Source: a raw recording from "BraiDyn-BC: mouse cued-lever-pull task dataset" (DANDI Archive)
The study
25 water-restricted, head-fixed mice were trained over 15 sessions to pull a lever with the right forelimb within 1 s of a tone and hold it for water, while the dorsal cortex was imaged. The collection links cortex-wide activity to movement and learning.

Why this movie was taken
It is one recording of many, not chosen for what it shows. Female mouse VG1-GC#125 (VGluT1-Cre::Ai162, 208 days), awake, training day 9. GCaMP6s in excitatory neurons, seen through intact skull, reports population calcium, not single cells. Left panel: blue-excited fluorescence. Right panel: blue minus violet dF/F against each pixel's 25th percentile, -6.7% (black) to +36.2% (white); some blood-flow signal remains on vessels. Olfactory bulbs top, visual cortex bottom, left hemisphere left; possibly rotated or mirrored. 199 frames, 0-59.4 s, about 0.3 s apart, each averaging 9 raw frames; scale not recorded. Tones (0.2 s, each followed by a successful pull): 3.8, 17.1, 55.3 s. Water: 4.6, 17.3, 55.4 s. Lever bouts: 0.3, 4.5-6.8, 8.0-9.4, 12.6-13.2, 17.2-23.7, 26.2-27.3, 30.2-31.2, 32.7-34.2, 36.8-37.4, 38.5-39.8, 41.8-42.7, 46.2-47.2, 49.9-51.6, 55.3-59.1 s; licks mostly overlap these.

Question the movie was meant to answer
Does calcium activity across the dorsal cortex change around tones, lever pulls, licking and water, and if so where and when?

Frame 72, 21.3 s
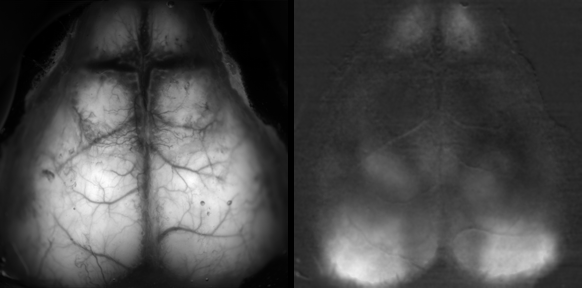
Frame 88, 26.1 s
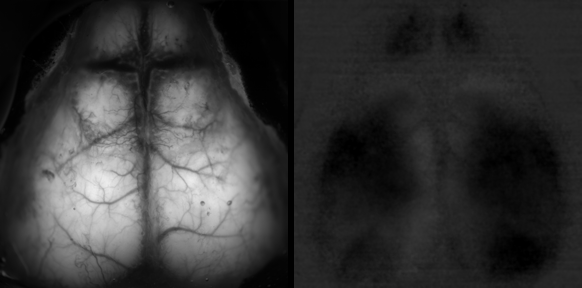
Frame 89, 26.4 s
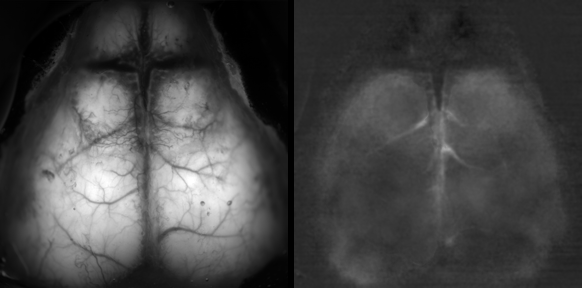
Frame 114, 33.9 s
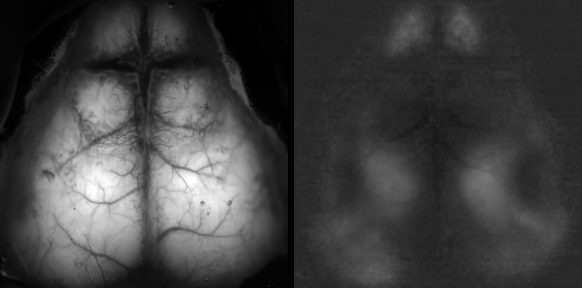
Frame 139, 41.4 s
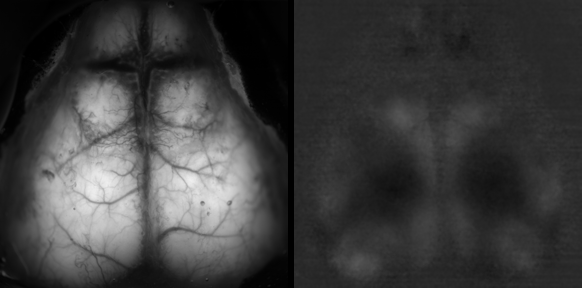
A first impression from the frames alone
Two of the three 'cued' pulls start within about 0.1 s of the tone, too soon for an ordinary reaction. Background times: tone 17.1 s with lever at 17.2 s, and tone 55.3 s with lever at 55.3 s, but 3.8 s with lever at 4.5 s. Established: sound-triggered forelimb actions normally need longer than about 0.1 s. Inference: the two later pulls were probably self-initiated or anticipatory and happened to meet the tone. Seen: the frontal-lateral response was strong only in the trial with a plausible reaction time (4.8-5.1 s) and weak in the other two (about 4-8%). This would explain why no tone response separates from the pull, and warns against treating all rewarded pulls as cue-driven.

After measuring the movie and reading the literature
Some pulls may meet the tone by chance
In one trained mouse, one of three rewarded lever pulls in this clip began less than a tenth of a second after the tone, so it may have been a self-timed pull that happened to meet the tone, but five tones cannot prove it, and the claimed weaker brain response on such trials does not hold up.

The decisive tests, session-wide timestamps and paw video, are not available here, and the in-clip test does not show cue-independence. What follows is a narrow case.

The reader said two of three rewarded pulls came too soon after the tone, and that frontal cortex answered strongly only on the slow trial. As listed, one of three is certainly under 0.1 s (55.3 s); the 17.2 s pull is 0-0.2 s after its tone, compatible with an ordinary quick reaction, since a mouse sound-cued lever study has a mode near 160 ms (PMC12370711).

A coincidence is plausible. Any pull restarts a 3-4 s wait, and this mouse pulls freely: 25 uncued gaps of 1.0-3.5 s in two clips, with hazard reaching 1.1 per second at 3-4 s (5 pulls, CI 0.36-2.59). Given hits, a mouse deaf to the tone would give two or more of three latencies below 0.15 s with probability 0.10-0.20. Against this, hazard after the tone was higher, 2.86 per second (5 pulls in 1.8 s, p = 0.16), and she answered 5 of 5 tones, which cue-blind pulling gives with probability 0.13. Mouse 63 pulls freely at a similar rate yet usually responds at 0.2-0.4 s. Tones falling late in her gaps reflect the rule, not her timing.

The frontal part fails. Peaks differ in 3 of 3 trials (16.8 against 6.5 and 7.8%), but both short trials began in a trough after a cortex-wide burst. Their rises, 12.4 and 11.2%, exceed 16 and 15 of 24 uncued pulls. On day 12 the same mouse reverses the pattern in 2 of 2 trials: rise 24.0 at 0.1 s latency and 9.1 at 0.8 s. All 12 ROI positions agree. Across five trials the small peaks follow a burst and the large ones do not (3 of 3, 2 of 2), but this is post hoc, and the large day-12 response may contain a burst. For the reader: the slow trial's rise exceeds 16 of 16 burst-free uncued pulls, and the medial frontal rise at 55.3 s is low (2.2%). Peak did not depend on baseline among uncued pulls.

Processing could matter: each frame averages nine raw frames (0.3 s), so imaging cannot order tone, pull and cortical onset on short trials; event times are to 0.1 s; the one-minute percentile baseline shifts absolute levels but not rises much; a one-minute excerpt contains only three of 86 tones, and residual vessel signal persists.

Nearest known work is PMC9671502, self-paced pulls spaced at 3 s without tones. The passages read of the source report no latencies. What remains is a caution: check latency before calling a rewarded trial tone-driven.

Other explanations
1. Genuine tone-triggered or tone-speeded pull (17.2 s about 50%; 55.3 s about 25%). For: hazard leans upward after tone, 5 of 5 tones answered; a sound-cued lever study shows modal latency about 160 ms in a representative session (PMC12370711), within the 0-0.2 s bound of the 17.2 s pull. Against: the 55.3 s pull is below 0.1 s.
2. Startle-like sound-evoked movement (about 10%). For: can be below 50 ms (established knowledge). Against: a 70 dB familiar tone. Not tested, no video.
3. Timestamp quantisation or threshold error (about 10%). For: 0.1 s listing, 30 Hz embedding. Against: water times independently put both pulls within about 0.2 s (55.3) and 0.3 s (17.1) of the tone.
4. Frontal size reflects latency or cue processing (about 10%). For: 3 of 3 trials in the main clip agree; the slow trial's rise exceeds all 16 burst-free uncued pulls; medial frontal rise at 55.3 s is low. Against: 2 of 2 day-12 trials reverse it; short-trial rises sit mid-distribution among uncued pulls; no frontal rise between tone and pull at 3.8 s (0.4, 1.6, -0.5).
5. The burst affects both pull timing and response: not excluded.

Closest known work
Nearest: PMC9671502 (opened in passages): mice under wide-field imaging make uncued, rewarded lever pulls with a 3 s lockout; four of six learned it, intervals peaking at 3 s. Same: self-paced pulling under a roughly 3 s wait rule. Differs: no tone, so no chance coincidence. PMC12005370 (opened in passages): rats, anticipatory releases and deadline models of premature responding; different task, no wide-field imaging. PMC12370711 (opened in passages): sound-cued bimanual lever task in mice, mode about 160 ms. PMC13738511 (opened, 2,031 characters only): phase of a spontaneous cortical rotation at the cue predicts whether mice pull. PMC5604087 (opened in passages): brief large epileptiform events in some GCaMP6 lines; a possible reading of the bursts, not established here. Left as new: only the caution that this dataset's rewarded trials may include coincidental pulls, unproven.

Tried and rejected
AGAINST my reading: post- versus pre-tone hazard 2.86 against 1.11/s, p 0.16; 5 of 5 tones answered (cue-blind P 0.13 at 1.1/s, but 0.00 to 0.68 across the CI); mouse 63 has a similar free hazard (0.82/s at 3-4 s) yet four of her/his five pulls within 1 s came at 0.2-0.4 s; Fisher comparison between mice p 0.22. No frontal peak-baseline slope among uncued pulls (-0.08, p 0.71), which does not support a simple trough correction. Slow trial's rise exceeds 16/16 uncued pulls without burst before or at onset. Short trials' absolute peaks exceed only 2/16 and 5/16 of these. Medial frontal rises: 11.7 slow, 8.3 and 2.2 short, uncued 2.6-9.1; the 55.3 s value favours the reader. Corrected: my first uncued comparison dropped three burst-contaminated pulls on day 9 only; redone with all pulls and with consistent exclusions, same conclusion. Hindlimb/parietal rises 19.8, 16.6, 12.8 against uncued 1.1-17.0. Tone-only response on missed tones: inconsistent.

